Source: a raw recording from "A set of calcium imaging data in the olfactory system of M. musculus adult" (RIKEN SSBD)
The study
In vivo two-photon GCaMP imaging (variant not recorded) of sensory neurons, their axon terminals in glomeruli, and mitral/tufted cells, comparing activity during nasal airflow (natural breathing, artificial sniffing or continuous flow) and during odors at several dilutions.

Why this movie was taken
It is one of a series of mixture recordings under periodic or continuous airflow, not chosen for what it shows. It films mitral/tufted cells in the olfactory bulb (dendrites in glomeruli, inferred). File labels suggest a valeraldehyde + amyl acetate mixture at 1:100000 (proportions unknown) and continuous airflow in place of sniff pulses; the odor itself may be pulsed. Both panels show the same 509 x 24 µm strip. Top: fluorescence (gray, brighter when calcium rises), lightly smoothed. Bottom: dF/F against the mean of 41-46 s, with 4 µm blur: black no change, red +30%, yellow +80%, white +150% or more, blue -25%, cyan -50%. The 188 frames, 0.106 s apart, each average 3 scans and cover 41.0-60.8 s of a 315 s recording. Stimulus times are not recorded; the first of six presentations is inferred to start at about 48 s, from other sampled trials of the series. No motion or bleaching correction, so movement or focus drift can mimic signal changes.

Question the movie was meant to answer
Does the calcium signal along the strip change around the inferred odor time under continuous airflow, and if so where, when and in which direction?

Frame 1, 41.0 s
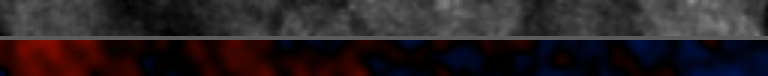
The mitral and tufted cells here carry GCaMP, so the strip reports calcium in the output neurons of the olfactory bulb, most likely in dendritic tufts that branch inside glomeruli. Each glomerulus gathers axons of sensory neurons sharing one odorant receptor. These axons release glutamate onto the tufts, while periglomerular and other interneurons inhibit both the terminals and the output cells, so an odor can raise calcium in one glomerulus and lower it in another. In other work, airflow alone also drives bulb activity, partly because sensory neurons respond to mechanical stimulation. Continuous flow removes the sniff rhythm, and the experiment asks what a dilute valeraldehyde and amyl acetate mixture, expected near 48 s, adds to that ongoing drive.

For now the output cells are in a pre-odor state, but not a uniformly quiet one. Broad brighter domains, several tens of micrometres wide with dimmer gaps between, are probably neighbouring glomeruli. The tufts at one end (the end domain) sit about 10% above their own 41–46 s average and the brighter tufts at the opposite end (the far-end tufts) about 2% below, which suggests spontaneous or flow-driven activity that differs between glomeruli. A single frame cannot separate this from slow focus drift.

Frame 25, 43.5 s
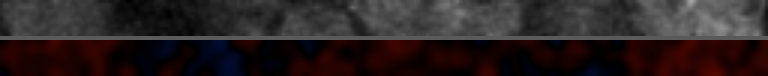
The output cells stay in their pre-odor state: calcium fluctuates around baseline with no sustained rise or fall in any glomerulus. The tufts of the end domain, which began about 10% high, are back near their mean within about 0.3 s, then go modestly above, below and above it again by 43.5 s. That argues against the slow drift, or a lasting difference between glomeruli, that I raised at 41.0 s.

These swings, mostly 5–9%, cover whole putative glomeruli, and not in step with the others: at 43.1 s the end domain dips while the far-end tufts rise, and at 43.2 s the large middle domain rises about 9% alone. The two halves of a domain change together, so photon noise is not the cause. In recordings of the same strip with artificial sniffs, all glomeruli rise and fall together every 0.6 s; here that shared rhythm is missing, as expected under continuous flow. Sister mitral and tufted cells share sensory input and are electrically coupled within a glomerulus, so brief local co-activation, spontaneous or flow-driven, is the likelier source. Small tissue movements could add to it, but one movement should not leave neighbours uncorrelated. An odor response will have to outlast or exceed this flicker.

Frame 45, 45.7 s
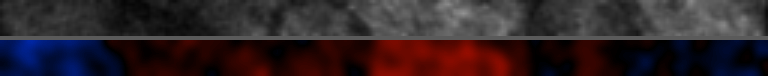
The output cells of one glomerulus probably fire together here, about 2 s before the inferred odor, so this looks like spontaneous or flow-driven activity. In the large domain about 110 µm wide, calcium dips about 7% at 44.2 s, recovers, dips again at 45.3 s, and by 45.7 s stands roughly 13% above its mean, the largest pre-odor swing so far. The rise fills the domain nearly to its edges, while the end domain, beyond the dim gap, falls about 8% below its own mean and the far-end tufts hardly change.

Such a uniform, bounded change fits co-activation within one glomerulus. Sideways movement should mainly alter edges, though a small local focus shift is not excluded. Shared sensory input, glutamate spillover and gap junctions among sister tufts could produce this synchrony. The opposite dip may reflect lateral inhibition, or simply independent fluctuation; one coincidence cannot tell. Whether the rise outlasts the flicker is not yet known.

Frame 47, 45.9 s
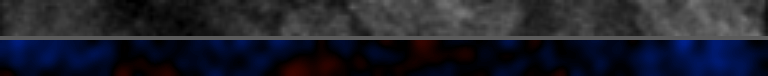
The rise in the large glomerular domain does not last: calcium signal there is still about 12% above its mean at 45.8 s, then returns to baseline by 45.9 s, across the whole domain at once. Losing all of it in about 0.1 s is quick, because calcium must be cleared and the indicator must release it. Yet in recordings of this strip with artificial sniffs, calcium in the far-end tufts falls by up to about 15% in one such step, so the speed does not rule out that sister tufts fired briefly and stopped. The fall stays inside the domain's unchanged borders, which a general tissue movement would not do, although a local focus shift remains possible.

The end domain is still about 5% low, and the far-end tufts, about 7% low, joined it while the large domain was still high. The lows outlasting its rise gives no extra support to lateral inhibition. With odor still about 2 s away, this remains pre-odor flicker, now shown to reach about 13%.

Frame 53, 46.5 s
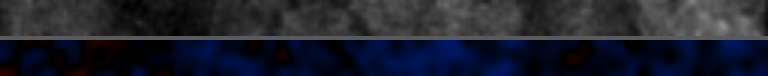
The output cells are still in their pre-odor state, and no glomerulus holds a calcium change for more than about 0.3 s. The end domain swings from about 5% below its mean at 45.9 s to about 3–6% above it at 46.0–46.2 s, then slips about 4% below again by 46.4 s. The large domain dips by roughly 4–6% over 46.0–46.1 s, recovers, and is about 6% low again at 46.5 s.

The far-end tufts also reverse, from about 7% low to slightly high by 46.1 s, so the lows I noted at 45.9 s were flicker too, not lasting suppression. Rises and falls are about equally quick, as they would be if the tufts fire in short, weak bursts around a tonic level. Domain borders hold their position, which argues against large sideways movement, and the domains change independently, so one shared movement would not explain them. Nothing here suggests early odor arrival.

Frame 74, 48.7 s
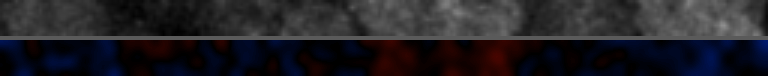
The output cells pass the inferred odor time without a clear response. The clearest change is in the end domain: its signal is about 5% low at 47.2 s, some 9% high at 47.6 and again at 47.9–48.0 s, with a partial dip between, and about 5% low by 48.3 s. It rises before 48 s and is gone soon after, so it does not look like a sustained odor response, although the onset time is only inferred.

This rise fills the domain up to its border, while the large domain goes from about 8% high at 47.7 s to 5% low at 48.0 s, and the far-end tufts sink about 9% at 48.2 s before recovering. Brief, glomerulus-wide bursts in sister tufts, each domain on its own timing, are possible. A local focus shift remains possible too.

By 48.7 s the large domain is only about 4% above its mean, well within its pre-odor range. The odor may be late, still reaching the receptors, or too weak for these glomeruli.

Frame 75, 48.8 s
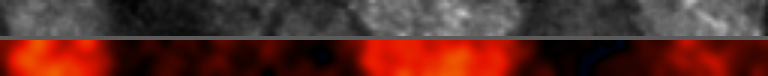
The output cells of three glomeruli now rise together, the first change clearly beyond the roughly 13% pre-odor flicker and probably the start of the odor response. Within about 0.1 s, calcium in the end domain jumps from just below its mean to about 34% above, and in the large domain from about 4% to 33%. The far-end tufts rise in the same step, from slightly low to about 15% above, more than any swing they made before. The dim regions change by no more than about 6%.

Odor-driven sensory axons probably release glutamate onto these tufts, and bursting mitral and tufted cells let calcium in. The roughly 0.8 s after the inferred onset could cover odor delivery, diffusion through mucus and transduction, if that onset is right. My suggestion that the odor was too weak for these glomeruli now looks unlikely.

Borders hold, against sideways movement, but a focus shift could also brighten several domains in one frame. Persistence will decide.

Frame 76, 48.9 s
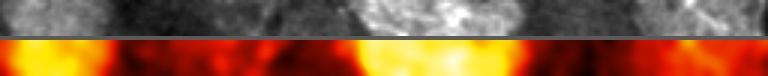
The output cells are strengthening a response that now looks very likely to be odor-driven. In the next 0.1 s, calcium climbs steeply in both leading glomeruli: the end domain goes from about 34% to 76% above its mean, and the large domain triples from 33% to about 104%. The far-end tufts reach about 37%. The leaders' rises, roughly eight times the pre-odor swings and within unchanged borders, make the focus shift I considered at 48.8 s much less likely.

Continued sensory glutamate, amplified by excitation among sister tufts, probably drives this bursting. The unequal sizes fit receptors with different sensitivity to the mixture, though dF/F also depends on baseline brightness.

The dim region between the two leaders now rises patchily by about 10–30%. Much of it peaks in its middle, away from both leaders, so some of this is probably local dendrites or a weakly driven glomerulus. The region beyond the large domain gains about 10%, most near its bright neighbours and least (about 5%) in its centre, as scattered or out-of-focus light from them would do.

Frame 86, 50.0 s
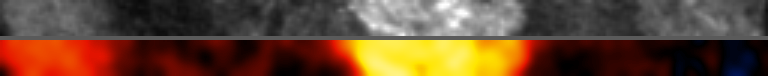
The odor response comes as two pulses about 0.6 s apart, shared by every responding glomerulus. The end domain reaches about 90% above its mean at 49.0 s, falls to about 44% at 49.4 s, returns to about 84% at 49.7 s and is down to 37% by 50.0 s. The far-end tufts follow the same course more weakly: about 39%, then 8%, 23% and baseline. The output cells of the large domain climb to at least 140% at 49.0–49.2 s, sag only to about 118%, peak again near 136% at 49.7 s and are still about 90% up at 50.0 s.

Such shared timing suggests that sensory drive itself arrived twice. The spacing matches the 0.6 s artificial sniff of the periodic recordings, and another continuous-flow recording of this strip shows the same double peak, so the odor was probably delivered in pulses although the carrier flow was steady. A rebound after inhibition is a less economical explanation. The second pulse nearly equals the first in the two leaders but is weaker in the far-end tufts, where adaptation or inhibition may be stronger; in other work, glutamate input to a glomerulus can adapt or facilitate over successive odor inhalations (PMC8059884).

The dim region between the leaders also pulses, to about 35% and then 20–30%, probably including local dendrites. The gap beyond the large domain reaches only about 10% and is lowest in its centre, so scattered light may account for most of it.

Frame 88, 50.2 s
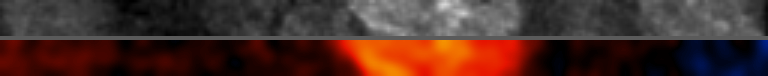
The output cells are now leaving their active state in every glomerulus that responded, about 1.4 s after calcium first rose. The large domain loses roughly half its signal in 0.2 s, from about 90% above its mean to 61% and then 42%, while the end domain falls from about 37% to 18% and then 9%. The dim region between them also sinks almost to baseline.

This stepwise fall, with borders unchanged and no third pulse, fits tufts that have largely stopped bursting and are clearing calcium. The end domain's faster decline is still within what this indicator follows, since calcium here falls as quickly between artificial sniffs in other recordings. Drive probably dropped because the odor ended, sensory neurons adapted or periglomerular inhibition caught up; without stimulus times these cannot be separated.

Part of the far-end domain sits about 5% low, which could be inhibition after the response, but remains within pre-odor flicker.

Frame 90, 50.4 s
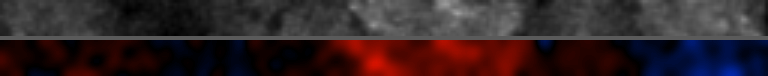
The output cells of the large glomerulus keep shutting down, and the rest of the strip is nearly back at its pre-odor state. Calcium there falls from about 42% above its mean to 27% and then 14%. Since 50.0 s the excess has at least halved every 0.2 s inside fixed borders, as expected when bursting has largely stopped and the tufts clear calcium through a fairly fast indicator. A few patches remain near 20%, perhaps dendrites that were more active or clear calcium more slowly.

The far-end tufts go the other way: the dip, confined to part of the domain at 50.2 s, now covers most of it at about 6%. Such spread, while the large domain is still above baseline, means these tufts have lost some of their ongoing drive. Reduced release from their sensory axons is one likely route, since in other work suppressed tuft calcium nearly always comes with reduced glutamate input (PMC8059884); inhibition of the tufts themselves is another. But its size and roughly 0.2 s duration are still within pre-odor flicker, so suppression remains tentative unless it persists.

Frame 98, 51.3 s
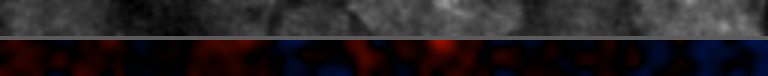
The output cells of the large glomerulus hold a weak tail of the odor response before nearing baseline. Calcium stays about 11–18% above its mean from 50.4 to 51.1 s, with patches near 25% at 51.0 s, then falls to about 9% at 51.2 s and only about 3% at 51.3 s. My 50.4 s picture of steady halving after bursting had largely stopped was too simple, since clearance alone would have removed this signal sooner. Residual sensory drive or continued low-rate firing probably holds it up, although a slow component of calcium clearance could contribute. The tail fills this glomerulus alone, as expected for its most strongly driven tufts. By 51.3 s only small patches stand out.

The far-end tufts stay about 6–9% low until 50.7 s, return to baseline near 50.9 s, then dip to about 9% low again at 51.2 s. Over this second they average about 5% below their mean, lower than in any second before the odor, so a modest, interrupted suppression becomes more likely. Reduced sensory release or intermittent inhibition could cause it; a focus shift remains possible.

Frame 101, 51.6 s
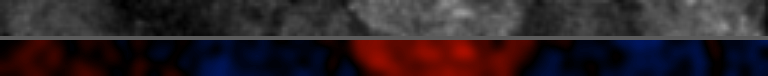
The output cells of the large glomerulus become more active again, or appear to, just as its response tail had run out. Calcium there stays near its mean at 51.4 s, is about 4% above by 51.5 s and roughly 14% by 51.6 s, filling the domain to its borders. My 51.3 s picture of a tail simply running down therefore needs qualifying. Sister tufts may be bursting together again on residual sensory drive or on release from periglomerular inhibition.

But the size matches the pre-odor rise of about 13% at 45.7 s, which filled this same glomerulus and then vanished within 0.1 s. Ongoing flow-driven or spontaneous activity could explain both, and a local focus shift is not excluded.

The far-end tufts remain only about 3–5% low, and part of the dim region between the leaders slips from slightly high to about 4% low. These opposite signs would suit lateral inhibition, but they are small and the far-end tufts were low before this rise began, so it cannot be the sole cause.

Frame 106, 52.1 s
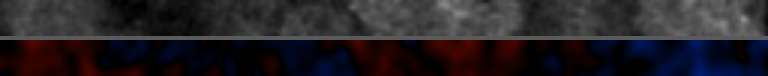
The output cells of the large glomerulus let their second, small rise subside gradually. Calcium stays about 13–14% above its mean through 51.8 s, slips to 9% at 51.9 s and is only about 4% up, in patches, by 52.1 s. The episode therefore lasted roughly half a second, unlike the 45.7 s rise I compared it with, which collapsed within 0.1 s. This slower fall suits a brief renewed burst among sister tufts followed by calcium clearance. Whether residual odor or ongoing airflow drove it cannot be told from one weak event.

The far-end tufts return to baseline at 51.8 s while the large glomerulus is still high, then sink about 4% as it fades. That timing argues against simple lateral inhibition from the large glomerulus. Averaged over the two seconds since 50.3 s they are about 4% low, beyond any two-second stretch before the odor (lowest about 2%), and the same glomerulus sinks by 6–9% after the odor in three other recordings of this strip. A weak suppression after excitation is therefore more likely than flicker here. The end domain's rise of 8–9% remains within pre-odor flicker.

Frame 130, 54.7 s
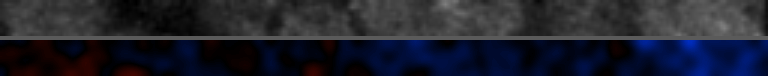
The output cells are back to flicker of pre-odor size, with no sustained odor response left. The large glomerulus rises about 10% above its mean at 52.9–53.0 s and again by 9% at 54.2 s, filling its borders while neighbours barely change, and is near or up to 5% below its mean at 53.4–53.8 and 54.7 s. Like the rises at 45.7 and 51.6 s, these probably reflect brief co-activation of sister tufts, spontaneous or driven by airflow. They make residual odor a less necessary explanation for the 51.6 s episode than I suggested, though local focus shifts remain possible.

The far-end tufts sit near baseline from 52.4 to 53.9 s, so the weak suppression after the odor lasted about two seconds at most. Their deepest dip of this stretch, about 8% at 54.7 s, comes when the large glomerulus is also low, which suits reduced shared drive or a focus shift better than lateral inhibition from it. The end domain reaches 8% at 52.5 s and 7% at 53.3 s, then fades to baseline.

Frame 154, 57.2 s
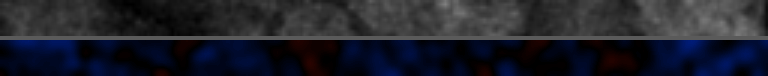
The output cells remain in their post-odor state: single glomeruli flicker briefly, and none repeats the odor response. In the large glomerulus, sister tufts go from slightly low to about 12% above their mean at 55.5 s, filling the domain to its borders, and fall to 4% one frame later. They reach 8% again at 55.8 s and 5% at 56.4 s and are about 4% low by 56.8 s. Brief co-activation by airflow or spontaneous firing is probable, but a local focus shift could produce changes this small.

Far-end tufts are about 5% low during the 55.5 s peak and rise to 7% at 55.9 s together with the end domain. The end domain then climbs on to 11% at 56.1 s, while the far-end tufts drop to about 8% low at 56.2 s. With signs sometimes opposite and sometimes shared, no fixed lateral inhibition is evident.

The dim region beyond the large glomerulus rises only about 4% at 55.1 s while both neighbours stay near or just below baseline, no more than it did before the odor. By 57.2 s most of the strip is at or slightly below baseline.

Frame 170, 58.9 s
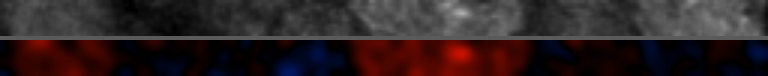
The output cells are still in post-odor flicker, with single glomeruli mostly rising in turn rather than together. The far-end tufts climb to about 8% above their mean at 57.7 s, then sit about 6% low by 58.0 s. At 58.4 s the dim region beyond the large glomerulus rises about 6% while both neighbours are slightly below baseline. This is a little more than its pre-odor swings and cannot be light from its neighbours, so the region may hold its own weakly active tufts.

The large glomerulus dips about 8% at 58.6 s, then stands about 12% high at 58.9 s, with the end domain at 8%. These two led the odor response, so shared input from airflow is plausible, but the rise is far smaller than at 48.9 s and only one frame shows it. A spot near 25% may be a more active dendrite, or a bright process moved slightly by the tissue.

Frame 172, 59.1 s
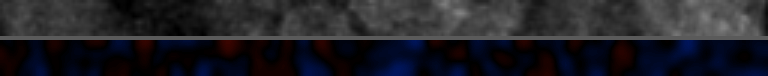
The output cells of the large glomerulus lose their small rise within about 0.2 s, so it was another flicker rather than a renewed response. Calcium there goes from about 12% above its mean at 58.9 s to a patchy 4% at 59.0 s, and lies about 2% below it by 59.1 s. This is somewhat faster than the decline after the odor, when the excess took roughly 0.2 s to halve, but the same glomerulus falls about as fast between artificial sniffs in other recordings, so a short burst that stops is sufficient; a local focus shift cannot be excluded.

The brightest spot fades in place with the rest, so it gives little support to a separately active dendrite. The end domain holds about 6% at 59.0 s and drops one frame later. The two glomeruli thus rose together but did not fall in step, which weakens a single shared cause, whether airflow input or whole-field movement.

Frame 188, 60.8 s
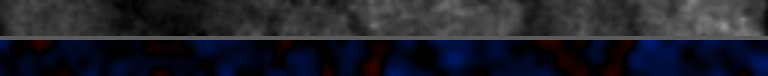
The output cells end the movie in post-odor flicker, with no second response. The large glomerulus makes one more brief rise, from about baseline at 59.4 s to about 10% above its mean at 59.6 s. It fills the domain to its borders, with patches up to about 18%, and is gone by 59.9 s; at 60.5 s the domain is about 8% low. The end domain rises about 5% with it, but its next small rise, 8% at 60.4 s, comes without the large glomerulus. The two are therefore only loosely coupled, as expected if spontaneous or flow-driven co-activation of sister tufts is mostly local, though focus shifts remain possible.

The dim region beyond the large glomerulus is about 4–5% up at 59.2–59.3 s while both neighbours are low, barely more than its pre-odor swings, so it supports a weakly active glomerulus there only faintly.

By 60.8 s most of the strip is 1–4% below baseline, which could be bleaching or focus drift as easily as reduced activity. Only the rise from 48.8 s, about 1.6 s long in its main phase and shared across glomeruli, stands clearly above this flicker.

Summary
Mitral and tufted cells collect glutamate from sensory axons in glomeruli, each normally serving one receptor type, while local interneurons restrain both. Under continuous airflow, their putative tufts flickered by up to about 13% from 41.0 to 48.7 s, often across a whole glomerulus and independently of its neighbours.

At 48.8 s the large, end and far-end glomeruli rose in the same 0.1 s step, the far-end one more weakly. The response then came in two pulses about 0.6 s apart: the large glomerulus reached at least 140% and then about 136%, the end domain 91%, 44% and 84%, and the far-end tufts 39%, 8% and 23%. The decay separated them. Far-end tufts were at baseline by 50.0 s and the end domain nearly so by 50.2 s, when the large glomerulus was still about 42% high. Its tail lasted until about 51.3 s, while the far-end tufts ran about 4% low for roughly two seconds. Pulsed sensory drive probably set the shared timing; differences in receptor drive, adaptation and inhibition probably shaped the rest.

From 51.5 to 60.8 s only small, brief fluctuations followed, some perhaps caused by focus shifts.

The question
The movie answers this largely. Calcium clearly rises at 48.8 s, about 0.8 s after the inferred onset: strongly in the large and end glomeruli, weakly in the far-end tufts, and patchily (to about 35%) in the dim region between the leaders. The gap beyond the large glomerulus gains only about 10%, least in its centre, which scattered light could explain. The 48.7, 48.8 and 48.9 s frames show onset, 49.1, 49.4 and 49.7 s the two pulses, and 50.2 s decay in place.

The one likely decrease is in the far-end tufts after the response, from 50.3 to 52.2 s. It is small, but its mean is lower than in any pre-odor stretch of that length, and the same glomerulus sinks in three other recordings of the strip. Single dips of 5–9% are not distinguishable from flicker.

Odor is the likely cause: the three other recordings show the same double-peaked rise starting at 48.6–48.9 s. Proof would still need stimulus times and an odor-free control. In the two recordings with periodic airflow all glomeruli also oscillate together every 0.6 s before the odor; here that rhythm is absent.

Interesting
1. Although the airflow was labelled continuous, the response had two peaks about 0.6 s apart in all responding glomeruli, and so did the other continuous-flow recording. Pulsed odor delivery is the simplest reading; a rebound after inhibition is an alternative. Confidence is high in the two peaks, moderate in the cause. Test it with a recorded odor trace at the nostril and imaging of sensory terminals.

2. Glomeruli that rose together ended at different times, from about 50.0 s (far-end) to 51.3 s (large), and the far-end tufts then dipped below baseline. This could reflect receptor affinity, adaptation, or reduced sensory release; in other work suppressed tuft calcium nearly always accompanies reduced glutamate input (PMC8059884). I am fairly sure of the order, but not of the cause. Test it with the other five presentations, each odor alone at several dilutions, and glutamate imaging alongside the tufts.

3. Flicker often filled one glomerulus to its borders (45.7, 53.0, 59.6 s) and was nearly uncorrelated between glomeruli, suggesting local co-activation of sister tufts rather than noise or one shared movement. Confidence is moderate; local focus shifts are not excluded. In rats, blocking the olfactory nerve did not reduce spontaneous bulb firing (PMC3166066), so the source may lie inside the bulb. Test it with a calcium-independent reference label, airflow switched off, and gap-junction block.

